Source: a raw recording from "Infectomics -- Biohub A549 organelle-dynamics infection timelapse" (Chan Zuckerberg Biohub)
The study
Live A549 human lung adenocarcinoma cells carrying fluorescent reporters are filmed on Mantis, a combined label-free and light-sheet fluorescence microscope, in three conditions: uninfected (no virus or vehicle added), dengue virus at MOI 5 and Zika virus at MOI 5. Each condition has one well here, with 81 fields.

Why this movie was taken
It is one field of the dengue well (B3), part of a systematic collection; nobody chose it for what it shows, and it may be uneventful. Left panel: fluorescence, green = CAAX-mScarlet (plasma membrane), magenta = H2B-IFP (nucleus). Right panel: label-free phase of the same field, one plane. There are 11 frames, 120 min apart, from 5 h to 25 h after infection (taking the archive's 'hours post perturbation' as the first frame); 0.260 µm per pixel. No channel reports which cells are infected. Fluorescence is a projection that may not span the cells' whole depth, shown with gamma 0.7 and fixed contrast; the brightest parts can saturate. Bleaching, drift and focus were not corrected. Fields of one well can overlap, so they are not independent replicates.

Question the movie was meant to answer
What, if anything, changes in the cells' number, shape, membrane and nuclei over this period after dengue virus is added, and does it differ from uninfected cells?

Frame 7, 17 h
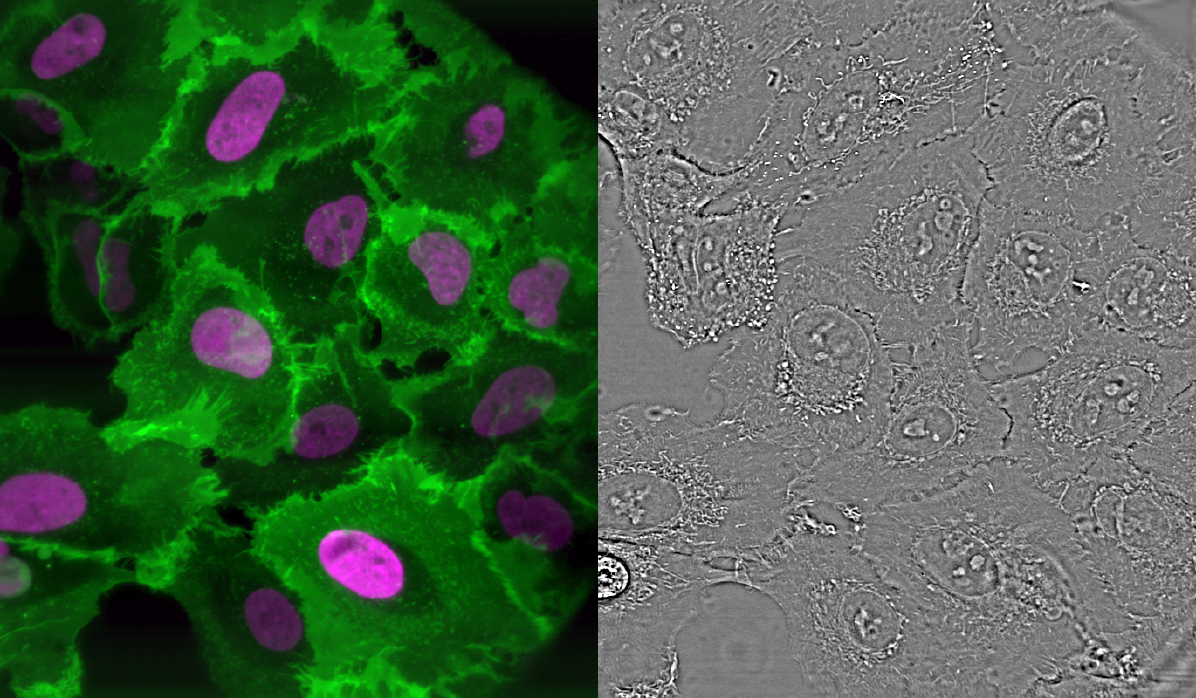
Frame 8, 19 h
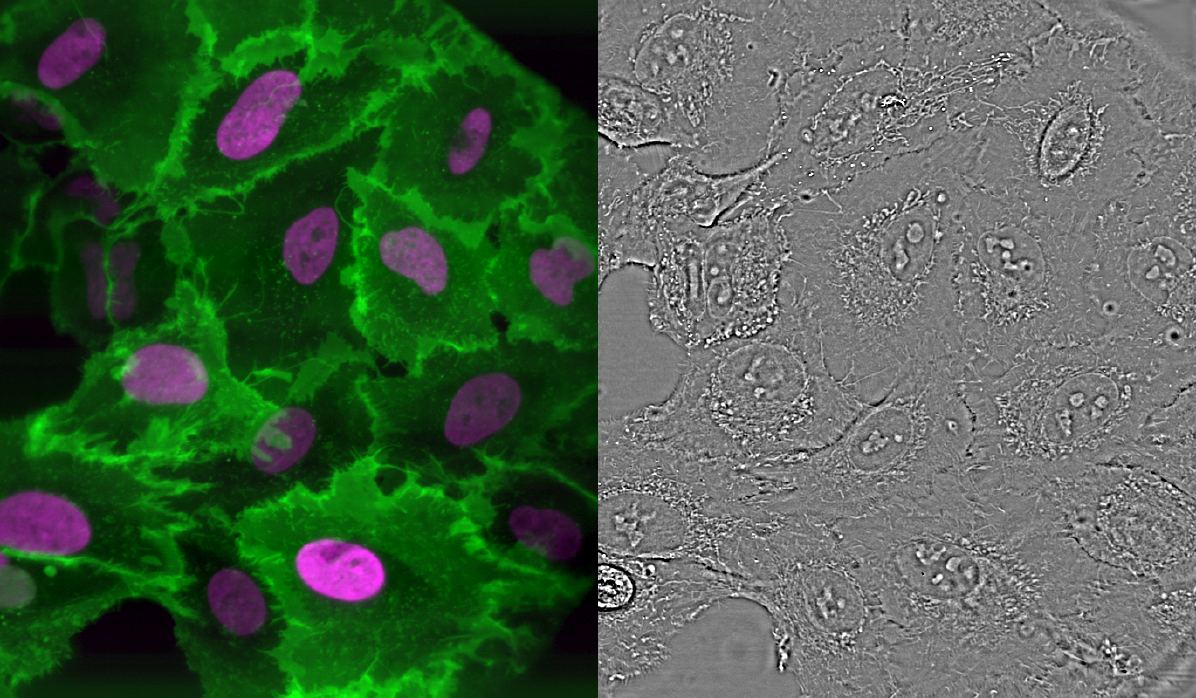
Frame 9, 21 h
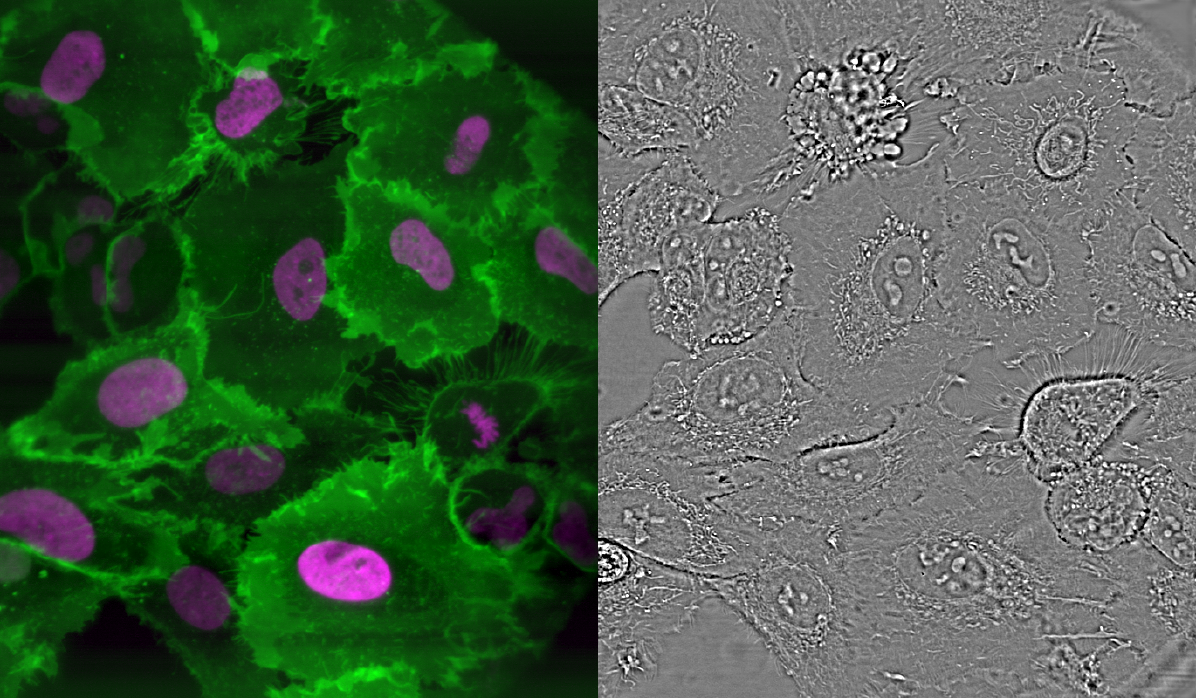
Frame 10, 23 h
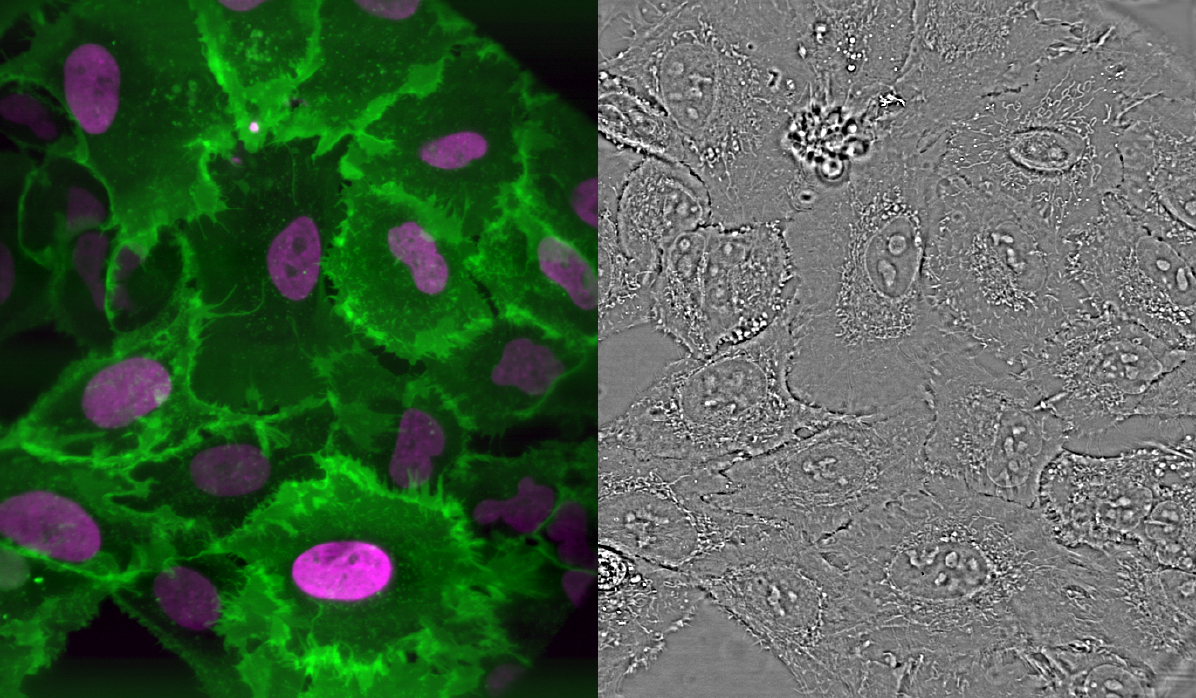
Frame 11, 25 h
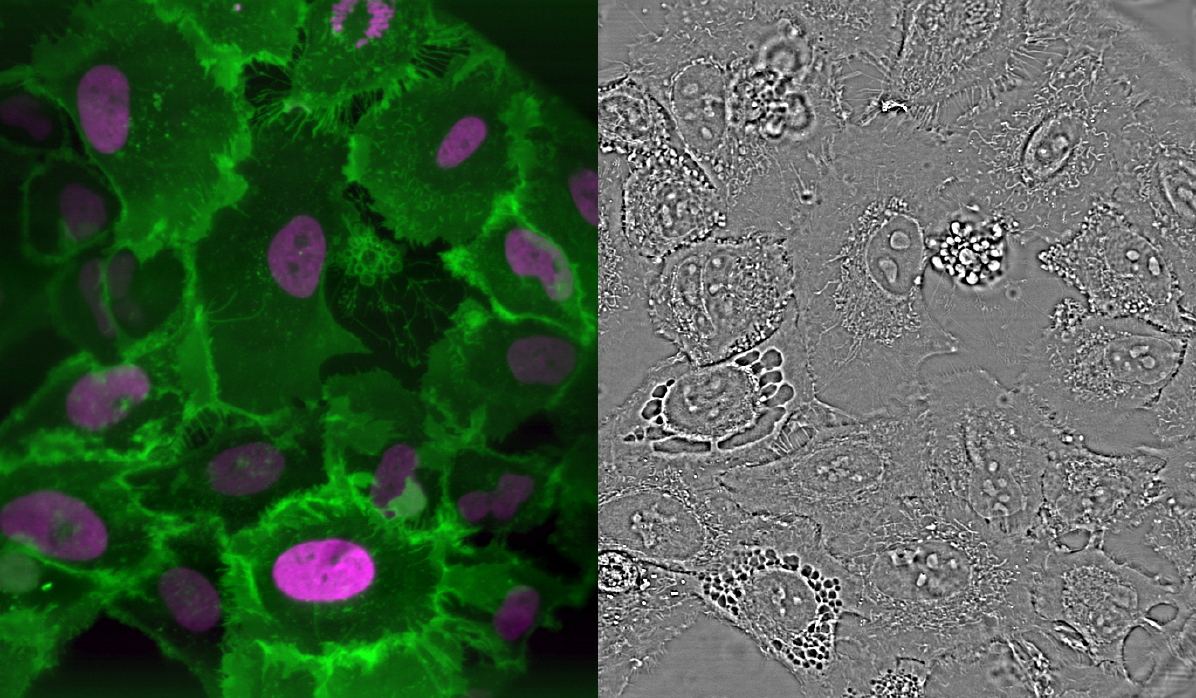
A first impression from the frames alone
Two separate cells fill with clear vacuoles within one 2 h interval while the cell between them does not. Seen: at 23 h neither cell shows large vacuoles. At 25 h the central cell has a necklace of large clear vacuoles around its nucleus, and the dim-H2B cell is packed with smaller, foam-like ones. Both nuclei still contain nucleoli, and CAAX does not clearly outline the vacuoles. Known: dilated ER, swollen endolysosomes, macropinosomes and a paraptosis-like state can all look like this, and Zika virus causes ER-derived vacuoles in other cells (PMC6971992). Inference: near-synchronous onset that spares the intervening cell suggests a cell-intrinsic threshold, such as viral load or cell state, more than a well-wide medium change. The weak CAAX outline mildly disfavours fresh plasma-membrane macropinosomes. The two vacuole sizes may be two stages or two compartments.

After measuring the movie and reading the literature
Some dengue-exposed cells suddenly fill with clear bubbles
About a day after dengue virus was added, five lung cells in three filmed fields were seen filled with clear bubbles, four of them within a single two-hour gap, while none was seen in two fields of uninfected cells; whether the virus caused it was not tested.

What is missing comes first: no viral antigen, organelle marker, vehicle control or replicate well exists in these movies, so the cause and the compartment are untested.

What is seen: five cells in three of three dengue fields contain many clear, low-phase compartments at 25 h, and none was seen in two of two uninfected fields viewed at four time points. In four of the five the same cell was unvacuolated at 23 h; the fifth, at the frame edge, has no dated onset. In the main movie, blob area rises from 6.1 to 42.4 um2 near cell A and from 6.4 to 83.7 um2 near cell B, while object numbers near three neighbours do not change. The first reader's observation stands, with one cell overlooked.

Measurements against a strong reading: the automatic cluster score exceeds the uninfected maximum of 7 in only two of five cells (15 and 8); A ties it and two cells are missed. Perinuclear texture also rises slightly in two spared neighbours. The CAAX test is inconclusive: borderline in A, absent in B, above chance in the 008005 cell and in ordinary texture. Median vacuole sizes differ little (3.85 versus 3.28 um2), so two compartments are not shown.

Could processing have made it? The phase panel is one plane, not a projection; unchanged sharpness (9.71 to 9.83) and normal neighbours argue against focus or splicing. Cell-wide foam in selected cells is not an expected reconstruction fault, though the raw volume was not available. The fluorescence projection does limit the CAAX test. Two-hour sampling makes any change within the gap look abrupt and near-synchronous.

The best reading is infection-associated swelling of an internal compartment, perhaps ER, with endolysosomes a serious rival. The cell-intrinsic threshold is not shown: all four dated onsets fall in the last interval, so a late common trigger acting on susceptible cells is possible. The Zika field shows edge-cut foam at 23 h and crescent spaces, suggestive only. Whether the cells die is unknown.

The record has no paper and mentions no vacuoles. The nearest work opened is dengue-induced vacuolation of blood monocytes at 24 h (PMC8121593); ER-derived vacuolation is known for Zika (PMC6971992; PMC7508361). The key Zika paper could not be opened. What remains new is only the live, single-cell timing in dengue-exposed A549: a new case of a known kind. Antigen, ER and LAMP1 staining with blind scoring of all fields would decide it.

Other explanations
Cause. Stress unrelated to viral replication (medium, light, inoculum carry-over): ~30%. The uninfected well received no vehicle. All 4 dated onsets fall in the last 2 h interval, which leaves room for a late common trigger acting on susceptible cells; a spared neighbour does not exclude it. Chance occurrence in an uninfected-like background: ~3%. Focus, reconstruction or splice artefact: <2%; median high-pass amplitude is 9.71 to 9.83 across frames 10-11 and neighbours are sharp.
Compartment. Endolysosomes ~35%: the round vacuoles of B, C and 004006 fit. Macropinosomes/methuosis ~10%: drug-induced in A549 (abstract); the CAAX result does not settle it. Lipid droplets <5%: they should look bright, these are dark (established knowledge).

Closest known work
Nearest opened: PMC8121593 (passages): dengue exposure vacuolates blood monocytes at 24 h (82.5% versus 24.1% mock), with TNF-alpha. Same virus and time; different cell, fixed stain, no single-cell timing.
PMC6971992 (opened in passages): review; Zika-infected cells form extensive ER-derived vacuoles seen by time-lapse and electron microscopy, then paraptosis-like death, citing Monel 2017. Similar picture; different virus, origin established there.
PMC7508361 (opened in passages): Zika in human myoblasts, paraptosis-like vacuolation by EM at 48 h.
PMC3847886 (opened in passages): dengue in HepG2, ER stress and more acidic MDC-positive vacuoles.
PMC5470047 (Monel 2017): tried, not available.
Abstract only: PMC9267113 (A549 methuosis by a drug); PMC9555206 (Zika vacuoles in neural progenitors); PMC6249643 (label-free live virus effects, vaccinia, herpes, rhinovirus).
Left as new: only the live timing (within one 2 h gap) in single dengue-exposed A549 cells.

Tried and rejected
Loose whole-frame vacuole counts: rejected, since uninfected fields gave 176 and 244 objects. Whole-frame totals of the stricter detector at frame 11: main 89, 004006 58, 008005 43, Zika 69, uninfected 25 and 52; 008005 falls below one uninfected field, so totals were not used. Cluster score: limited, 2 of 5 cells above the uninfected maximum. CAAX rim: inconclusive, no rimmed-vacuole positive control. Nuclear shrinkage as a death sign: rejected, a spared cell also shrank. Tracking lost A before frame 8 and the cell between before frame 9; the tracker's spared upper-left pair was poorly segmented and not used. One script failed and was rerun. DENV 004008, DENV 006002 and UNINF 001000 were not opened (limit of five).

